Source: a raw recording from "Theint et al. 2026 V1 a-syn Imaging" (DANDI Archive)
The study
Lewy body dementias involve alpha-synuclein aggregates in cortical neurons and impaired visual perception. Thy1-jRGECO1a mice were injected in primary visual cortex (V1) with alpha-synuclein pre-formed fibrils, which seed aggregates, or a control solution, then imaged awake through a cranial window over the following months.

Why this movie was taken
It is one of many recordings of spontaneous or visually evoked activity, not picked for its content, so it may be uneventful. Upper layers of V1, head-fixed mouse, 1 month after injection; fibrils or control is not stated. jRGECO1a brightens in neurons and their processes when they fire; it does not show aggregates. Left: fluorescence. Right: dF/F against each pixel's 30th percentile, black 0% to white +60%; faint flickering grain is photon noise. By protocol, gratings in one of 8 directions were shown for 1 s to the opposite eye, with 3 s of gray between; onsets and directions are not recorded. Excerpt of 59.6 s, 150 frames about 0.4 s apart (4 raw frames averaged, so brief events are blurred). Pixels 1.1 µm. Frames rigidly aligned; motion in depth remains; bleaching uncorrected.

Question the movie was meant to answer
Which neurons or processes, if any, change in fluorescence while gratings are shown, when, and where in the field?

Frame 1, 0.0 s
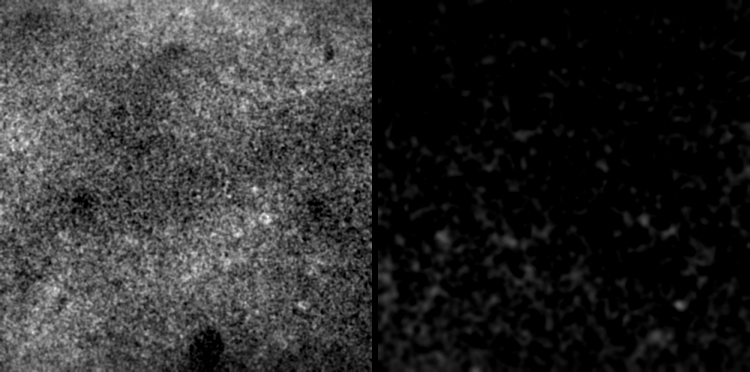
This is a sheet of neuropil in upper V1 of an awake mouse, where the dendrites and axons of Thy1-expressing, mainly excitatory neurons intermingle with sparse cell bodies and blood vessels. When a neuron fires, calcium enters through voltage-gated channels, binds jRGECO1a and brightens it within tens of milliseconds; the signal then decays over several hundred. A grating drives V1 cells tuned to its direction, through thalamic input and local recurrent excitation, so successive directions should recruit different subsets. Running and arousal can also raise activity across the whole network. The recording probes whether such responses occur a month after injection, when seeded aggregates could be disturbing synapses, though neither treatment nor aggregates can be read from the images.

At this moment the network is near its resting level. Indicator-filled processes give a diffuse glow, interrupted by dark gaps that are probably vessels or their shadows, and only a few small bright or ring-like profiles stand out, possibly somata with unlabelled nuclei. Their brightness alone need not mean firing, since resting indicator level also sets it. The dF/F shows only weak, scattered patches, somewhat denser in the half of the field containing the largest dark gap. These could be slight neuropil activity, a small depth shift or early unbleached signal; no cell is clearly active.

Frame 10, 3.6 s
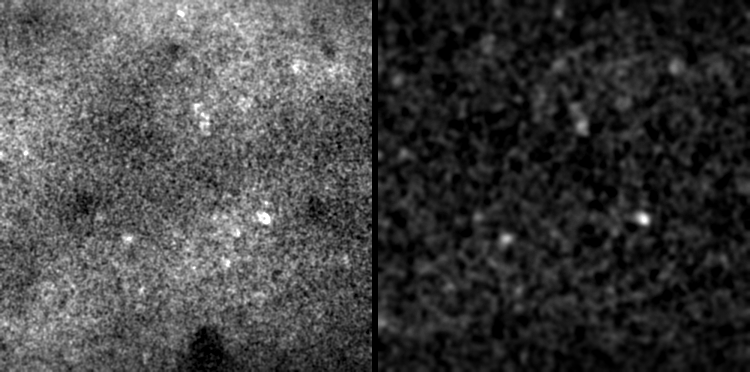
A few neurons or thick dendrites have started firing, one after another rather than together. The first are the bright ring-like profile noted at the start, probably a soma, and a left-edge pair; both light up at 0.4 s, the soma is back near rest by 0.8 s and the left edge soon after, so these are brief events. One compact profile in the upper-middle field, about 10 µm across, then switches on at 2.0 s, peaks at 2.4 s, is still bright at 3.2 s and is fading by 3.6 s. That exceeds the indicator's decay after a single spike, so it probably reflects a burst or repeated spiking. By 3.2 s two other profiles are active, near the top and far right; the right one is back near baseline by 3.6 s. Now the ring-like soma fires again, 3.2 s after its first event, with another profile left of centre.

This sparse recruitment fits tuned V1 cells answering a grating, but spontaneous firing would look the same, and staggered onsets do not mark a shared trigger. The diffuse neuropil signal is also higher at 3.6 s, by about 6%, perhaps from weak distributed input or a small depth shift.

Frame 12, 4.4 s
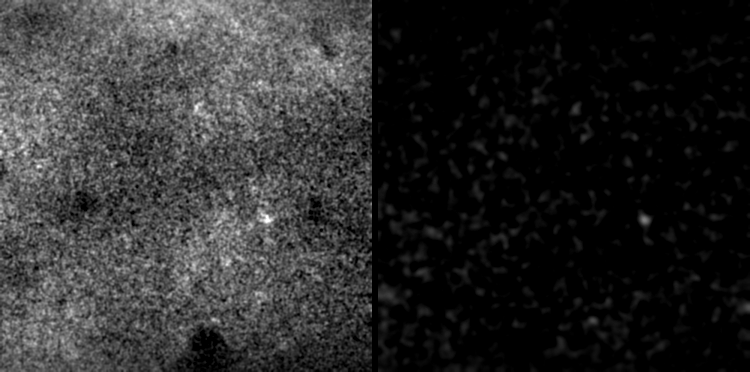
The brief bout of firing is ending, and most active profiles are returning to rest. The ring-like profile stays strongly bright through 4.0 s, so it probably kept spiking for a few hundred milliseconds, then falls to a weak residue by 4.4 s as calcium is pumped out and unbinds from jRGECO1a. Its counterpart across the field has already dimmed by 4.0 s and is lost by 4.4 s, and the upper-middle profile has nearly finished its decay. One new profile lights up nearer the large dark gap at 4.0 s and is gone by 4.4 s, probably a short burst or a few spikes.

The surrounding neuropil also falls below its earlier level across almost the whole field. Withdrawal of shared synaptic or arousal drive could do this, but so broad a drop could equally be a small depth shift, which would also exaggerate the fading of individual profiles. The sequence resembles the end of a grating response, though nothing here ties it to a stimulus.

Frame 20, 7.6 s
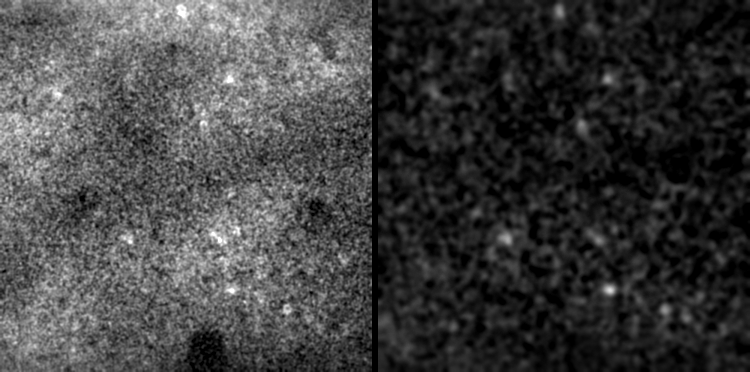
The local network falls nearly silent, then a wider set of neurons or processes is recruited, including several that fired one cycle earlier. Two profiles still light up at 4.8 s, so the earlier bout trailed off rather than ending at 4.4 s, and by 5.6 s almost nothing is active. A close pair on the left then fires around 6.0–6.8 s, possibly parts of one cell, with one member still raised at 7.2 s. By 7.2 s the upper-middle profile of the first bout is strongly active again and a small cluster below it is weaker. At 7.6 s several more scattered profiles join, the strongest above the large dark gap.

The far-right profile fires at 6.8–7.2 s, and the left-of-centre and top profiles at 7.6 s; each was active close to 4 s before. Return of the same cells at the spacing of the grating cycle favours visual drive more than the bouts' timing alone, though two cycles cannot establish locking.

The neuropil brightens across the field at 7.6 s, as shared synaptic or arousal drive would do, though a depth shift could contribute. Depth alone is less likely for the compact profiles: the upper-middle one fades while others rise.

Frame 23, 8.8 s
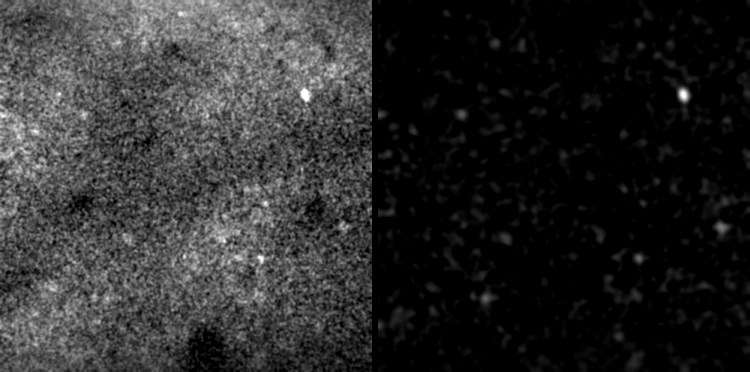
The wider recruitment collapses within about a frame, and the network returns to sparse firing by single cells or processes. Most profiles active at 7.6 s are near baseline by 8.0 s and the strongest one, above the large dark gap, has fallen by about half, as expected after a few spikes. The left-of-centre profile, which also fired at 3.6 s, instead peaks at 8.0 s and leaves only a weak residue by 8.8 s, so it probably kept spiking for longer. Another, right of centre, switches on at 8.4 s and is already weakening at 8.8 s.

At 8.8 s an upper-right profile that was silent at 8.4 s flares to the strongest signal in the field, probably a high-frequency burst. The neuropil falls steadily meanwhile, so this cell or dendrite is not riding on a field-wide rise. Shared input may be waning, though a depth shift could also dim the neuropil. This isolated burst could be spontaneous or a narrowly tuned response; its timing alone cannot tell.

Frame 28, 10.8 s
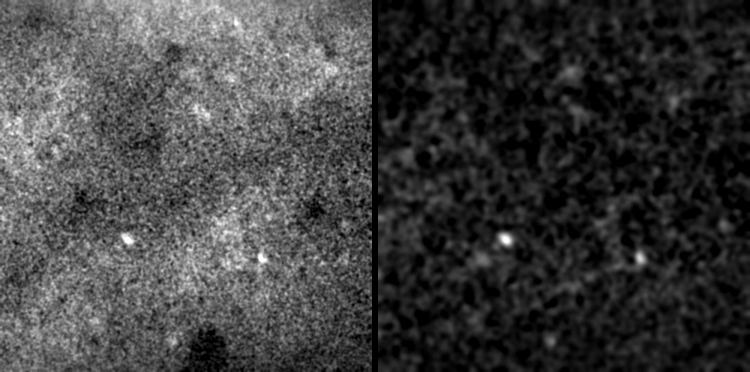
Activity passes from one isolated neuron or process to another, until two fire strongly together as the neuropil rises. The upper-right burst is still at about 60% of its peak at 9.2 s and lost by 9.6 s; with a half-decay near 150 ms in Thy1-jRGECO1a cortex [PMC6181368], that much signal 0.4 s later suggests spiking continued briefly before calcium was cleared. The left-of-centre profile that fired at 3.6 and 7.6–8.4 s becomes active again at 9.6 s, holds through 10.0 s, sags at 10.4 s and flares to its strongest so far at 10.8 s. This rebound is more than slow indicator decay, so the cell probably fired at least twice. A lower-right profile, faint at 8.8 and 9.6 s and near baseline in between, also jumps at 10.8 s. An upper-central profile is briefly active around 10.4 s.

The field-wide neuropil rise at 10.8 s could reflect shared synaptic or arousal drive, or a depth shift. The depth shift could inflate both flares, but the left-of-centre profile was already active against quiet neuropil at 10.0 s. The rise comes 3.2 s after the last high point, so it only loosely fits a 4 s grating cycle.

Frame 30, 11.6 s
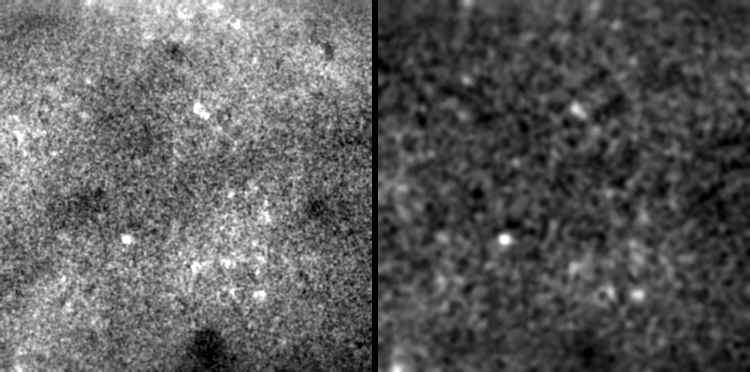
A field-wide surge of neuropil activity now accompanies a spread of firing from isolated neurons or processes to local groups. The neuropil climbs from 10.8 s to about 14% above baseline at 11.6 s, by far its highest level yet, so 10.8 s was only the start. Many dendrites and axons are probably being driven together, by sensory input, arousal or both.

The left-of-centre profile stays near its peak through 11.2 and 11.6 s, longer than a brief burst would explain, so its cell probably spiked repeatedly. Its lower-right partner is largely lost by 11.2 s, so the two shared only a brief overlap. A cluster in the lower-left corner lights up at 11.2 s and largely fades by 11.6 s, when another group appears between the lower centre and lower right and an upper-middle profile brightens. Such clusters could be branches of one active dendritic tree or neighbouring cells sharing input.

The main vessel-like gaps, including the slit at upper right that has been visible from the start, keep their places. A change of focus is therefore not evident, though a small one could add to the rise.

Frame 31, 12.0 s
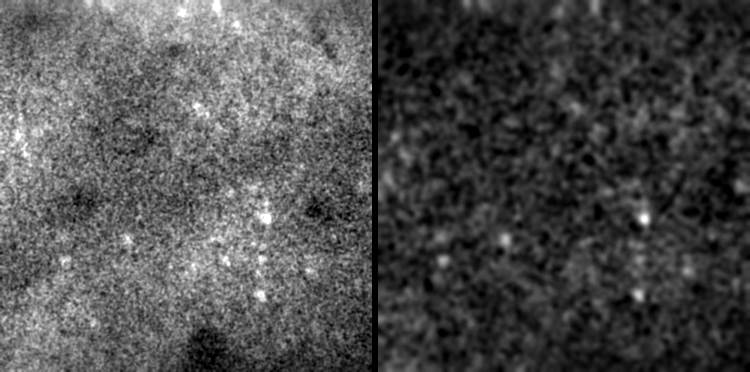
The left-of-centre cell or process eases off its sustained firing, and the ring-like soma right of centre takes over as the strongest in the field. The left-of-centre signal drops to a moderate residue at 12.0 s, as calcium clearance after the last spikes would produce, and the upper-middle profile fades with it. The ring-like soma, which fired at 0.4 and 3.6–4.0 s and is barely raised at 11.6 s, flares at 12.0 s, probably through a new burst about 8 s, or two grating cycles, after its last one. A profile below it stays active, with fainter spots roughly in line between them. Dendrites of one cell could lie this way, but neighbouring cells sharing input would look similar. Weaker profiles also appear at lower left and farther right.

The neuropil dims from its peak, though it is still well above baseline, as these profiles brighten, so a field-wide rise does not explain them. Shared drive is probably waning while selected cells keep firing.

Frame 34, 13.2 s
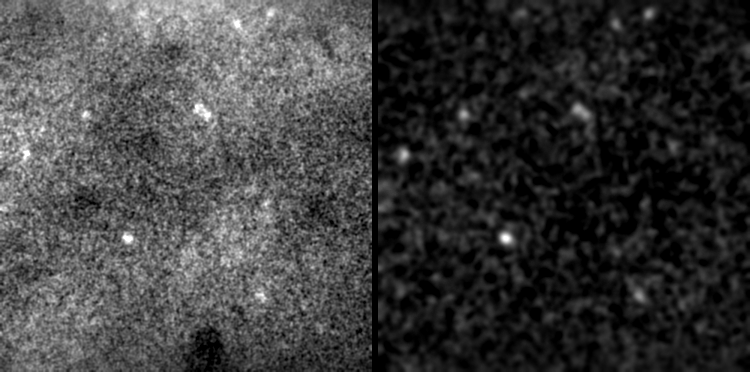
Firing passes from the ring-like soma and its lower-right neighbours back to the left-of-centre cell and scattered others, as the shared background activity falls. The ring-like soma stays strong through 12.4 s, with a second spot just above it; both weaken at 12.8 s and are nearly lost by 13.2 s, as expected once spiking stops and calcium is cleared. The lower member of this line is lost at 12.8 s but weakly active again at 13.2 s without its partner. That favours separate cells, though branches of one dendrite can also activate separately.

The left-of-centre profile, which had decayed to a weak signal by 12.4 s, jumps at 12.8 s and is the strongest by 13.2 s, so the same cell probably fired a new burst. Left-edge and upper-left profiles strengthen alongside it, and an upper-middle one switches on at 13.2 s. They rise while the neuropil darkens, so a field-wide increase cannot explain them. The fine texture of the tissue blurs slightly at 12.8–13.2 s, so the brain probably moved a little, perhaps with the animal, and this may contribute to the darkening.

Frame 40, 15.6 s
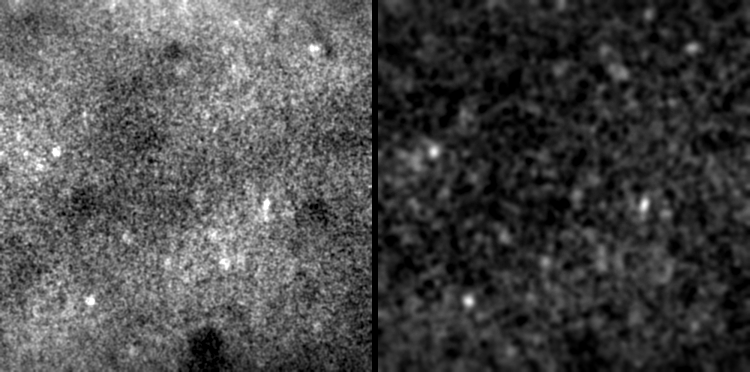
The network goes quiet around one persistently active neuron or process, then recruits another scattered set. The left-of-centre profile stays strong from 12.8 s, peaks at 14.0 s and is only a faint residue by 15.6 s, so it probably kept spiking for more than 2 s, longer than a 1 s grating. It does so while the neuropil sinks to a low point at 14.8 s, so it is not following shared drive. The upper-middle profile is lost by 13.6 s, whereas a lower-left corner and an upper-right profile flare at 14.0 s and mostly fade by 14.4 s.

By 15.6 s new left and lower-left profiles fire as the neuropil rises. The spot just above the ring-like soma, weak since 14.8 s, becomes strong while the soma itself stays quiet, so these neighbours are probably separate cells or processes. Neuropil has now been high near 3.6, 7.6, 11.6 and 15.6 s, which fits the 4 s grating cycle. Evoked drive is therefore plausible, though onsets are unknown and movement may contribute.

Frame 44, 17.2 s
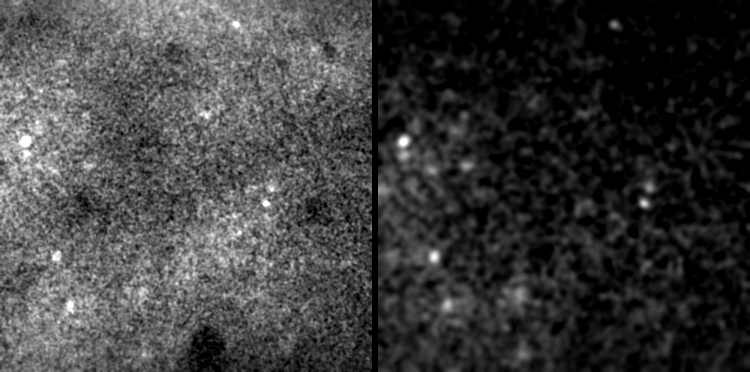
The active set turns over as the raised neuropil signal of the last note fades. The newer lower-left neuron or process strengthens from 15.6 s and stays intense through 16.4 s, so it probably fired repeatedly, with two weaker neighbours beside it. It falls to about half at 16.8 s and to a trace by 17.2 s. Ending spikes and calcium clearance suffice, since jRGECO1a signals in Thy1 lines halve in roughly 150 ms [PMC6181368]. One neighbour brightens further at 16.8–17.2 s as it fades, so the two are not strictly coupled.

A left-edge profile flares at 16.8 s and persists with a weaker companion, while another lower-left profile becomes strong at 17.2 s; both rise against falling neuropil. The site just above the ring-like soma resolves into several spots that trade brightness, either separate small processes or one passing through focus.

The neuropil drops most in the upper right, suggesting local drive or uneven movement. Its fall after 16.4 s still fits the 4 s cycle, but firing clearly outlasts it.

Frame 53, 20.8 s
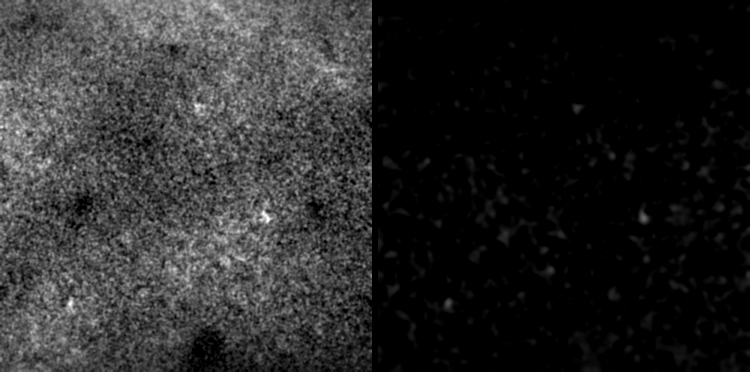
A new group of neurons or processes fires at lower left, then activity collapses across the field within one frame. The left-edge site dims by 18.0 s and flares again at 18.4 s, so it probably fired anew; the lower-left profile seen at 17.2 s stays active through 18.8 s. Both are faint or lost by 19.2 s, when three neighbouring profiles light up together. One of them is the intense site of 15.6–16.4 s; another strengthens into 20.0 s and persists to 20.4 s while its partners fade, so its cell or process probably kept spiking. The others may be branches of it or neighbours sharing input. A site to their right, active around 17.6 s, fires again at 19.6–20.4 s, alongside an upper-middle ring and a right-edge profile. The left-of-centre cell joins at 19.6–20.0 s and the ring-like soma, weakly, at 20.4 s, both near the phase of the 4 s cycle at which they fired at 3.6 s.

Neuropil has been raised for most of the time since 10.8 s. At 20.8 s it falls below baseline almost everywhere and keeps sinking, and the bright profiles are traces or gone. The vessel-like gaps and fine texture are unchanged, so the fall most likely reflects withdrawal of shared drive, perhaps the end of an aroused or running bout, with calcium clearance completing it; a small depth shift is not excluded.

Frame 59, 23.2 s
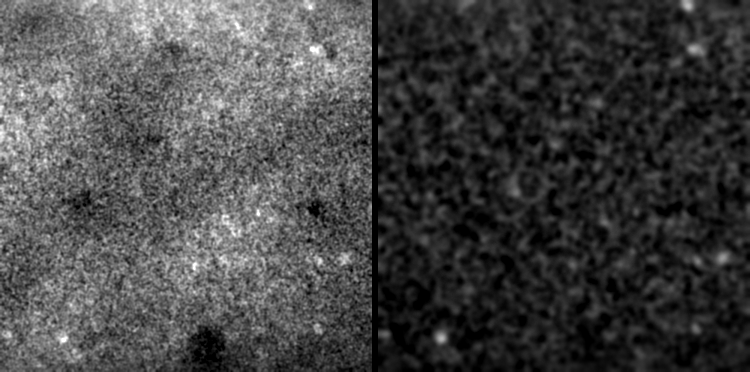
The local network recovers from its quietest point so far, and a new scattered set of neurons or processes fires. Almost nothing rises above baseline at 21.2–21.6 s; neuropil then climbs through 22.0 s to a raised level at 22.4 s. Upper, left-edge and two right-side profiles light up then. The lower-right one is the far-right site that fired at 2.8–3.2, 6.8–7.2 and 18.8 s; it strengthens at 22.8 s and weakens by 23.2 s, so its cell probably kept spiking for several hundred milliseconds. Its events fall at nearly the same phase of a 4 s cycle, skipping some cycles, as a cell tuned to a few of the grating directions would do. Three lower-left neighbours appear at 22.8 s, but only one stays bright at 23.2 s, as two upper-right profiles switch on. Several look ring-like in the fluorescence, consistent with somata whose nuclei exclude the indicator.

Neuropil is high again at 22.4–23.2 s, as a 4 s grating cycle would predict, though refocusing could contribute.

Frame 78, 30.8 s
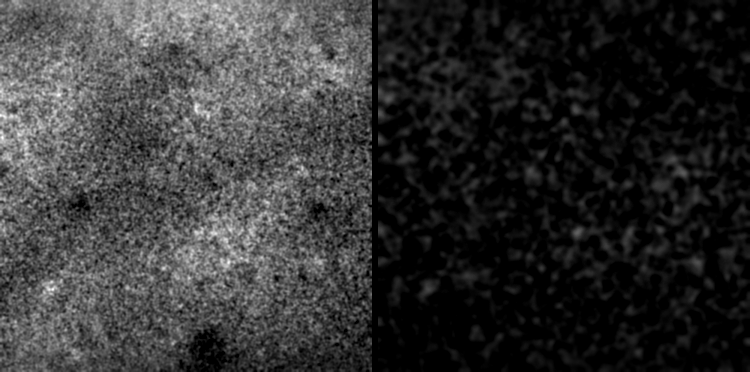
The local network goes through another round of sparse firing, in which two familiar cells return on the 4 s cycle, then falls nearly silent. The left-of-centre cell fires at 23.6–24.0 s and the ring-like soma, with the spot above it, at 24.0–24.4 s, each about 4 s after its last event and at the phase it showed at 3.6 s. A left-edge site is active with them, is lost at 24.8 s and flares again at 25.2–25.6 s, when the neuropil is lower, so its cell or process probably fired twice rather than following shared drive.

An upper-right cell bursts at 26.0 s, at the site that burst at 8.8 s, and more strongly at 28.8–29.2 s, when the left-of-centre cell is also active, this time about 1 s later than usual in the cycle. In between, the lower-left corner site of 22.8–23.2 s fires again, peaking at 27.2 s. By 30.8 s almost nothing stands out.

Repeated firing at a preferred phase makes grating drive likely for the left-of-centre cell and ring-like soma, although both skip cycles and the former sometimes fires outside that phase. Neuropil is raised at 26.8–29.6 s and sinks by 30.8 s while the vessel-like gaps stay in place, so waning shared drive is plausible.

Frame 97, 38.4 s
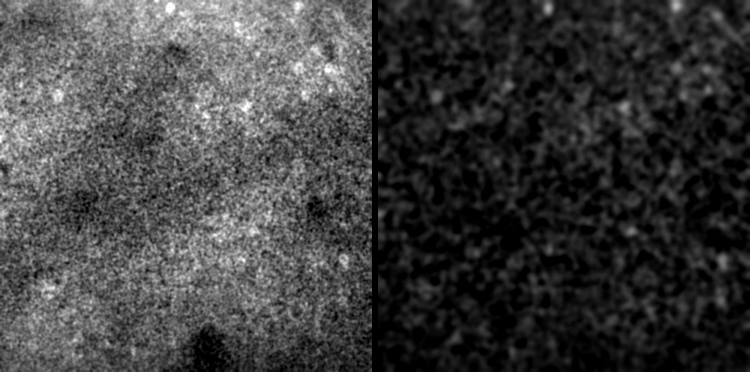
Two neighbouring cells right of centre fire at different phases of the cycle, then activity spreads to scattered neurons or processes in the upper field. The ring-like soma, the upper-right member of this pair, fires at 32.0 and 32.8 s, with neuropil near its lowest and a right-edge profile active, and again at 35.6–36.4 s beside the left-of-centre cell at 35.6 s. Its neighbour, about 20 µm away, is bright at 34.4 s and weakly raised at 38.4 s. Each recurs after about 4 s but at its own phase, so they are probably different cells with different response timing or tuning.

An upper-middle profile flares alone at 33.6 s, and a lower-left one rises over 34.4–35.2 s, so it probably kept spiking. At 38.0 s compact upper-left and upper-right profiles light up, followed at 38.4 s by several more along the top, with modestly raised neuropil; shared drive is plausible, though local refocusing could add.

Neuropil does not rise at 32.0 s although the ring-like soma fires at its usual phase, so the cycle is kept better by single cells than by the diffuse signal.

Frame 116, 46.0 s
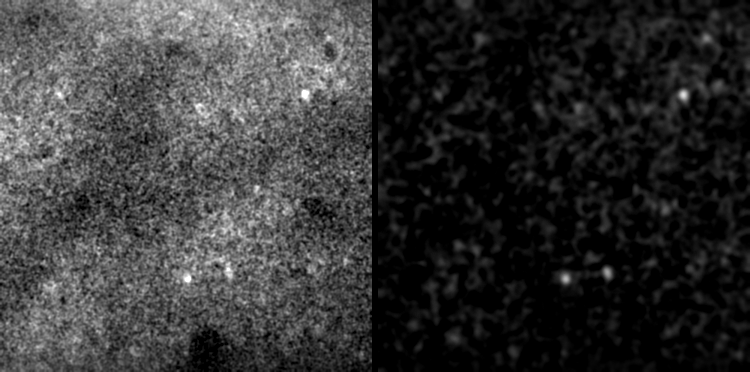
The local network keeps cycling between near silence and sparse firing, and its diffuse and compact signals come apart. Most of the upper-field group is gone by 39.2–39.6 s, as expected after brief spiking, while a far-right profile flares at 38.8 s and a left one at 39.2 s. A left-edge site then fires intensely at 40.0 s and decays over the next second; the left-of-centre cell, weakly, and the ring-like soma join at 39.6–40.4 s, their usual phase. By 40.8–41.2 s an upper-left site, a site near the top and the upper-right burst site are active. After a quiet frame at 42.0 s the left-edge site, a neighbour and the ring-like soma fire together at 42.4 s, for once off the soma's usual phase, and fade.

At 44.8 s neuropil rises broadly with almost no strong profile. By 45.2 s it is low again, yet the upper-right site switches on, peaks at 45.6 s and is still bright at 46.0 s, when a close pair above the large dark gap is also lit. The diffuse rise could be subthreshold or axonal input, or a depth shift; these compact events are probably local bursts.

The upper-right site has fired at 38.0–38.8, 40.8–41.2 and 45.2–46.0 s, typically a second or two after the phase preferred by the ring-like soma, as a delayed or offset response might, though spontaneous firing remains possible.

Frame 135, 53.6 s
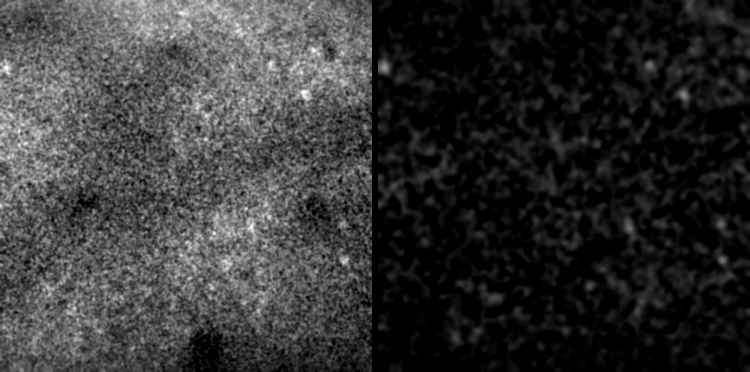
The local network drops to near silence, then recovers only weak, scattered firing, with one upper-right site re-engaging on the 4 s cycle. That site and the pair above the large dark gap are lost by 47.2 s, when an upper-middle profile fires beside a faint diffuse patch, possibly its own dendrites or neighbouring neuropil. The left-of-centre cell fires weakly at 47.6–48.0 s, again at its usual phase. By 48.4 s the whole field is near or below baseline while the vessel-like gaps keep their places, so shared drive probably waned, though a depth shift is not excluded.

A lower profile and the far-right site fire at 50.8 s, and a right-edge profile at 51.6–52.0 s while neuropil is low. Neuropil then rises broadly at 52.8–53.2 s with few compact events, again separating diffuse input from strong local firing.

The upper-right cell or process is active at 45.2–46.4, 49.6–50.0 and, more weakly, 53.6 s, and silent in the frames between. Three successive cycles at one phase fit grating locking. A sharply tuned cell need not answer successive directions, so broad tuning or a response to the stimulus's end is more likely; chance bursts are not excluded. By 53.6 s weak left-edge and right-side sites have joined.

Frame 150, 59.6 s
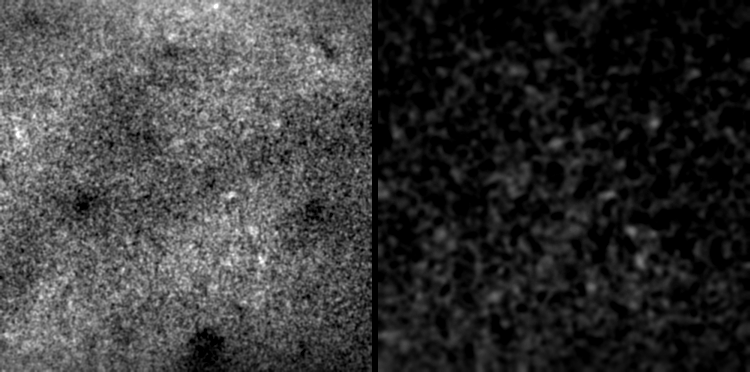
The local network rebounds, falls silent and rebounds again, while one upper-right cell or process fires repeatedly. The familiar upper-right burst site is still active at 54.0 s. A separate one, beside the small vessel-like gap, is raised at 54.4 s against quiet neuropil, flares strongest at 55.2 s as neuropil peaks with far-right and lower-right profiles, and is decaying at 55.6 s; it fires again at 58.4 s. The left-of-centre cell is active at 55.6–56.4 s and the ring-like soma at 56.0–56.4 s, with a left-edge profile. All are gone by 56.8 s, probably brief bursts, and the pair once more fires at the phase of the 4 s cycle it showed at 3.6 s.

By 57.6 s the whole field is near or below baseline, then neuropil is broadly raised at 58.4 s and low again at 59.2 s. The main gaps stay in place, so loss and return of shared drive is plausible, though a depth shift is not excluded. By 59.6 s the upper-right site is quiet and only weak right-of-centre spots remain over modest neuropil. The recording thus ends with sparse activity in which a few cells keep the grating rhythm, although no event can be assigned to a particular direction.

